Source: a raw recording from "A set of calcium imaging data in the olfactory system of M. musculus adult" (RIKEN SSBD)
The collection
Two-photon GCaMP imaging of sensory neurons, their axon terminals in olfactory bulb glomeruli, and mitral/tufted cells in living mice, comparing activity during nasal airflow and during odors at several dilutions.

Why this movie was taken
It is one trial of a concentration series that includes benzaldehyde and valeraldehyde mixtures and a blank. The mouse is tracheotomized, with artificial sniffing, one cycle per 0.6 s (inferred). GCaMP3 reports calcium in mitral/tufted cells, inferred to be their dendrites in glomeruli. The odor, a mixture containing benzaldehyde at 1:8100, is read from the file label; proportions are unknown. Both panels show the same 509 x 24 µm strip, 0.66 µm per pixel. Top (gray): fluorescence, fixed contrast, lightly smoothed. Bottom: dF/F against the mean of 48-53 s, 4 µm blur: black no change, red +30%, yellow +80%, white +150% or more, blue -25%, cyan -50%. The 207 frames are 0.106 s apart, each the mean of 3 scans, from 48.0 to 69.8 s of a 73 s recording. Stimulus times were not recorded; onset near 55 s is inferred from sampled trials of this series. There is no motion or bleaching correction, and detector offset is not subtracted.

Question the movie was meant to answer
Does fluorescence in the strip change during the odor trial, and if so where, when and in which direction?

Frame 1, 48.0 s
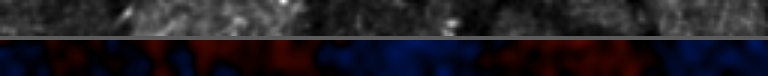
Mitral and tufted cells, the output neurons of the olfactory bulb, are close to their resting state here, with calcium differing modestly between neighbouring territories. Each cell normally sends an apical dendrite into one glomerulus, where axons of sensory neurons sharing one odorant receptor excite it with glutamate, and local interneurons limit that drive or suppress the cell. GCaMP3 reports the resulting calcium entry, a slow proxy for depolarization and firing. The strip appears to cross several glomeruli: patches of brighter, fibrous neuropil roughly 75-110 µm wide, a plausible glomerular size, are separated by dimmer gaps, and the few very bright spots may be thick dendrites or small cell bodies.

Even before odor, the system is not silent in principle, because sensory neurons in other work also respond to airflow, and here air is drawn through the nose every 0.6 s. Two patches sit slightly above their own baseline, while the region between them and the one at the far end sit slightly below. Those offsets follow tissue territories, so glomeruli may be at different phases of airflow-driven or spontaneous activity, though one frame cannot exclude noise or slight movement. The trial asks whether the benzaldehyde-containing mixture excites or suppresses each territory beyond this background.

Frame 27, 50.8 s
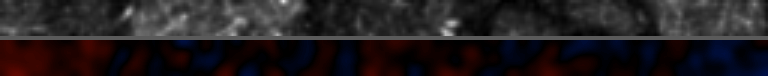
The mitral and tufted cells are already paced by airflow before any odor. Calcium in the brightest glomerulus-like patch rises and falls by about 6-7% around its mean once every 0.6 s, peaking near 48.5, 49.1, 49.7, 50.2 and 50.9 s, which matches the artificial sniffing cycle. The far-end territory swings about as much, the dim central territory roughly half as much, and none of them settles at a new level, so the offsets seen at 48.0 s were transient.

Dendrites in one glomerulus share sensory input, and in other work nasal airflow itself drives spiking of sensory neurons [PMC13116878], so each air draw probably delivers a small burst of excitation. The two weaker patches show little or no rhythm, as expected if airflow sensitivity differs between receptors and hence between glomeruli. Sideways tissue movement is too small to explain swings of whole territories, though slight axial movement could add to them. Any odor response must exceed swings of about ±10% or persist over several cycles.

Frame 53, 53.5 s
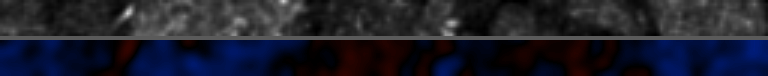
The mitral and tufted cells keep the same airflow-paced rhythm, with each glomerulus-like territory holding its own phase. Compared with the brightest patch, the outer neuropil beyond the oblique process at its edge peaks about 0.15 s earlier in each 0.6 s cycle, the far-end territory about 0.2 s earlier, and the dim central territory nearly half a cycle away, so central and bright dendrites usually oppose each other. The two weaker patches drift by up to about 6% with hardly any airflow rhythm.

These fixed offsets fit airflow-driven input exciting different glomeruli at different moments. The mix of cells could add to them, because mitral and tufted cells lock to different sniff phases in anesthetized mice [PMC7378796]. Phase changes abruptly at the patch borders and takes intermediate values, which a single rigid movement would not easily produce, although axial movement may contribute. The dips at 53.5 s are troughs of this rhythm and are not evidence of odor suppression.

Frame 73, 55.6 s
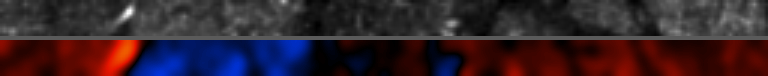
The mitral and tufted cells now appear to begin an odor response that differs between glomeruli, close to the inferred onset near 55 s. Through 55.1 s the territories keep their 0.6 s airflow rhythm. The slender oblique process at the edge of the brightest patch, probably a thick apical dendrite, then gains calcium at 55.3 s and reaches roughly +40-50% by 55.6 s, several times its pre-odor swings. It brightens in place, so depolarization and calcium entry are more likely than drift, though axial movement is not excluded.

By 55.5-55.6 s, the outer neuropil and the two weaker patches also rise, each to about +10%. That is small but just above anything they did before odor, which suggests sensory input starting to reach several glomeruli. The far-end territory briefly reaches +12% at 55.4 s, about the size of its earlier peaks. Dendrites in the brightest patch instead fall to about -12%. Local interneurons or a loss of sensory drive could be responsible, but troughs near -10% occurred in the rhythm before, so suppression needs to persist to be convincing.

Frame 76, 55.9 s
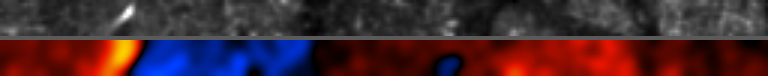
The mitral and tufted cells' responses are diverging further, with some dendrites gaining calcium while a neighbouring glomerulus stays low. The oblique process climbs from about +40-50% to +70%, consistent with continuing depolarization and calcium entry. The two weaker patches rise together from about +9% to +20-25%, led by the patch nearer the far end, probably because sensory input is building there. That is already several times their pre-odor fluctuations.

Dendrites in the patch beside the process sink from -12% to -15%, up to a sharp border, just when their airflow rhythm should have been swinging upward. This missed peak is the first real sign of suppression, though it is only half a cycle. The process is clearly not following that patch's input and may serve another glomerulus. Interneuron inhibition or a loss of tonic sensory drive could lower calcium there.

The far-end patch and the outer neuropil sag by about 5% and recover within the 0.3 s, as expected from their airflow rhythm, so the sag says little about the odor response.

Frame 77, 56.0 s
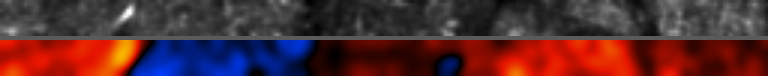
The mitral and tufted cell dendrites outside the oblique process are now gaining calcium as a group, as expected if a burst of sensory input, perhaps from one air draw, reached their glomerulus. Within about 0.1 s their neuropil goes from about +15% to +28%, far above its pre-odor peaks of about 7%, and the spot of tissue at its outer end brightens too.

The process itself has stopped climbing, easing slightly to about +60-70%. It may belong to this same glomerulus, having filled with calcium before the surrounding fine dendrites, but continuity is not visible, and the two already peaked at different moments of the airflow cycle before odor.

The two weaker patches edge up to about +25-35%, well beyond their pre-odor range, while the patch beside the process stays about 12% below baseline. Excitation and reduced activity thus meet at the process. Slight axial movement could contribute to such a fast rise, so its persistence over further airflow cycles matters.

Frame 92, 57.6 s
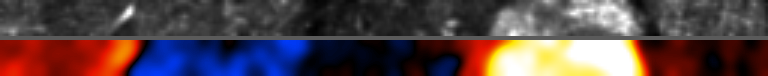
Mitral and tufted dendrites in one glomerulus are now strongly excited, and a second, weaker response is established beside the oblique process. Calcium in the two weaker patches climbs from about +30% to around +120-150% by 57.6 s. It pauses near +43% at 56.3-56.5 s and then rises fastest at 56.6-56.9 s, as expected if each air draw adds a step before slow clearance and GCaMP3 kinetics let the signal fall. The dimmer tissue between them joins in, so my earlier "two patches" are probably one glomerulus, about 100 µm across.

The outer neuropil has a real response too: it peaks at +38-41% near 56.2, 56.7 and 57.3 s and never falls below about +20%, so odor excitation rides on its airflow rhythm. The process averages about +55% over each cycle. The far-end patch also rises modestly, with peaks of +16-20%, and is only at a trough of its rhythm at 57.6 s.

The patch beside the process stays 7-16% below baseline through every cycle, and its airflow swings shrink to about half. That makes suppression much more convincing, whether by interneurons or by weaker sensory drive.

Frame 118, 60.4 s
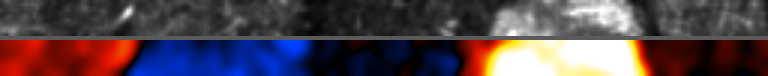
The mitral and tufted dendrites of the strongly excited glomerulus settle on a calcium plateau averaging about +150% for nearly 3 s. A ripple of about ±10% at the 0.6 s airflow period rides on it, in step with the rhythm of the suppressed patch. Odor input therefore probably renews with each air draw about as fast as calcium is cleared, though indicator saturation could also flatten the top.

The patch beside the oblique process remains at about -14 to -15% averaged over nearly five airflow cycles, its rhythm still halved, so sustained suppression is the better reading. Interneuron inhibition is possible, but in other work suppressed mitral and tufted calcium signals were nearly always accompanied by less glutamate release onto the same dendrites [PMC8059884], so a loss of sensory drive is at least as likely.

The outer neuropil adapts: its cycle average falls from about +30% to +15%, while the airflow swings continue. The far-end patch returns to baseline by about 59.4 s. The process declines only slightly, from about +53% to +43%, and peaks at a different moment of the cycle than the outer neuropil, so its membership in that glomerulus is less certain.

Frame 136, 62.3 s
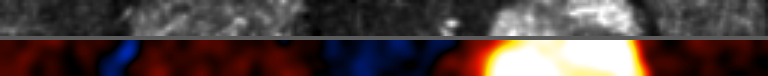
Several odor responses end almost together, while the strongly excited glomerulus stays active. The oblique process still peaks near +50% at 60.7 s and +36% at 61.4 s, then loses calcium quickly, crossing baseline at 61.9 s and reaching about -11% by 62.3 s. This fits fading excitatory drive followed by calcium clearance; the undershoot could be inhibition or slight axial movement.

Dendrites in the adjacent patch reach their lowest level, about -19%, at 61.4 s. They rise to -7% at 61.7 s, dip once more and then reach +7% at 62.3 s, back at the height of their pre-odor airflow peaks. That recovery argues against bleaching as the main cause of their earlier dimming, and fits release from inhibition or return of sensory drive. The far-end patch rises at the same time, to about +17% at 62.1 s, as if responding to the change itself, and the outer neuropil's cycle average starts to fall from about +15%. Together these changes suggest that odor delivery stopped near 61.5 s, about ten air draws after the responses began.

The excited glomerulus still averages close to +150%, so persistent input or slow calcium clearance must be sustaining it.

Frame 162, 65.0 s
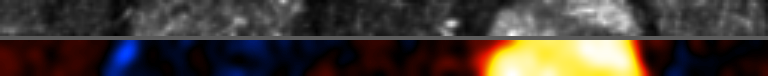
The mitral and tufted cells are mostly returning to their airflow-paced background, but two odor aftereffects remain. The suppression beside the oblique process has lifted: that patch again swings about ±7% every 0.6 s around a mean slightly above baseline, its full pre-odor rhythm. The dim central territory is once more nearly half a cycle away from it, as before odor, and the outer neuropil's cycle average settles near +5%.

The process itself sinks to about -20 to -24% by 63 s and stays there for over three airflow cycles, and its own airflow rhythm almost disappears. A silenced dendrite would lose both its tonic calcium and its rhythm, so lingering inhibition, lost excitatory drive or a calcium-activated potassium current after strong firing could be responsible. A lasting focal change is still possible, although its neighbours show no matching step.

Dendrites in the excited glomerulus finally lose calcium, their cycle average falling from about +147% to +125%. The airflow ripple does not fade with it but reaches about ±14%, a rhythm this glomerulus barely showed before odor. Airflow-paced input therefore probably still excites these cells, perhaps from residual odor, on top of slow calcium clearance.

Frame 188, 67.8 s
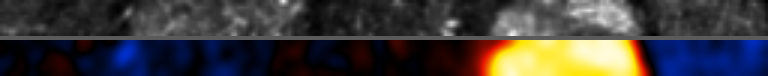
The mitral and tufted cells have largely returned to airflow-paced activity, with one glomerulus still carrying a slowly fading odor response. Its dendrites do not simply clear calcium: while the cycle average falls from about +125% to +104%, they swing about ±15% every 0.6 s, for example from a peak near +124% at 66.4 s to a trough near +88% at 67.4 s and back to +124% at 67.7 s. The patch beside the oblique process rises and falls in step with them, by about ±7% around baseline, so the two glomeruli now share an airflow phase. The far-end territory peaks about 0.2 s earlier in each cycle and the outer neuropil somewhat less than that, the same order as before odor. Airflow input thus probably reaches these groups at different phases, riding on the slow decay in the excited glomerulus.

The process stays at about -20% until 66.4 s, then eases to about -13% by 67 s. This partial recovery favors a waning inhibition, afterhyperpolarization or loss of drive over bleaching, though a focal shift remains possible.

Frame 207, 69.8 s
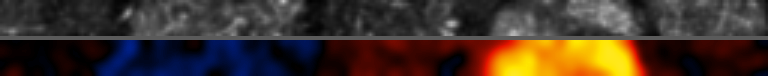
The mitral and tufted dendrites of the excited glomerulus are still clearing calcium at the end of the movie, with airflow-paced swings on top of a slow decay. They fall to about +70% at 69.2 s, rebound to +100% at 69.5 s and drop to +66% by 69.8 s. The patch beside the oblique process follows the same sequence, at about -8%, +10% and -5%, while the far-end and central territories do the opposite. This is one full 0.6 s cycle of the rhythm seen in most territories since the start, but in this glomerulus it was almost absent before odor. Its dendrites are therefore probably still receiving input with each air draw some 8 s after the other responses ended, so slow clearance alone does not explain the elevated calcium. Breathing-like axial movement could add to the swings.

The process remains about 10-15% below baseline, so its undershoot outlasts the neighbouring suppression; its cause remains open.

Overall, this trial shows strong, long-lasting excitation in one glomerulus, weaker transient excitation of the outer neuropil and the process, and suppression of the patch between them and the central territory. Whether residual odor or a lasting increase in responsiveness sustains the late activity cannot be decided here.

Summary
Mitral and tufted cells send dendrites into glomeruli, where sensory axons excite them and local interneurons can suppress them. GCaMP3 reports the resulting calcium slowly. Before about 55 s most territories swung once per 0.6 s air draw, by up to about ±10%, each at its own fixed phase, probably reflecting airflow-driven input. Near the inferred odor onset their activity diverged. An oblique process, probably an apical dendrite, gained calcium from 55.3 s, and the outer neuropil beyond it rose to peaks of about +40% by 56.2 s before adapting. The patch on the other side fell to about -15% on average, with its airflow rhythm halved, until about 61.5-62.2 s. One sharply bounded glomerulus began to rise at 55.6 s, climbed fastest around 56.6-56.9 s and held near +150% past 62 s, probably because repeated air draws matched calcium clearance. Near 61.5-62 s the process fell below baseline, where it stayed, while the patch recovered. The excited glomerulus declined slowly with a growing 0.6 s ripple and still swung between about +66% and +100% at the end. The far-end territory rose briefly at onset and again near 62 s; the central one changed little.

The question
Yes, fluorescence changes in both directions. One glomerulus about 100 µm across goes from near baseline before 55.5 s to about +130% at 57.6 s and +150% from 58 to 62 s, and remains elevated at 69.8 s. The process (about +55% falling to +40%, 55.3-61.5 s) and the outer neuropil (cycle average about +30% falling to +15%) rise transiently. The patch beside the process falls, averaging 10-17% below baseline from 55.5 to 61.5 s; its lowest points, near -19%, are deeper than its -10% troughs before odor. All sizes are minimum estimates because detector offset is included. In the blank trial of the same field none of these changes occurs, while the 0.6 s rhythm is present; there the patch drifts only about 5% and the central territory rises by about 12% from about 55.8 to 61 s, so that small response is not odor-specific. In valeraldehyde-mixture trials (1:100 and 1:300) the patch suppressed here is excited above +100%, and the glomerulus excited here falls about 25%. Odor is therefore the likely cause, although stimulus times, repeats of this dilution and benzaldehyde's own contribution are missing.

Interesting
1. The process gained calcium 0.3 s before the large glomerulus began to rise and over 1 s before its steepest rise. Inputs may differ in odor sensitivity, or the process may belong to a tufted cell, a type that is more sensitive than mitral cells in slices [PMC7782477]. Confidence is high for the delay, low for its cause. Repeats with recorded valve times, several dilutions and traced dendrites would test this.

2. After excitation, the process stayed about 13-24% below baseline from about 62.5 s and nearly lost its airflow rhythm, while its neighbour's suppression had lifted. Inhibition, lost drive or a calcium-activated potassium current could silence tonic activity. Confidence is moderate that it is real, low about mechanism, since a focal shift remains possible. A calcium-insensitive reference dye, electrical recording and local receptor or channel blockers would separate these.

3. The excited glomerulus barely followed airflow before odor (under ±1%) but swung about ±17% with each 0.6 s cycle at the end, some 8 s after the other responses stopped. Residual odor may still arrive with each air draw, or the cells may have become more responsive. Confidence is high for the rhythm, moderate that it is neural, because axial movement could contribute. Pausing the airflow, measuring odor at the nose and imaging sensory axon terminals in the same glomerulus would test this.

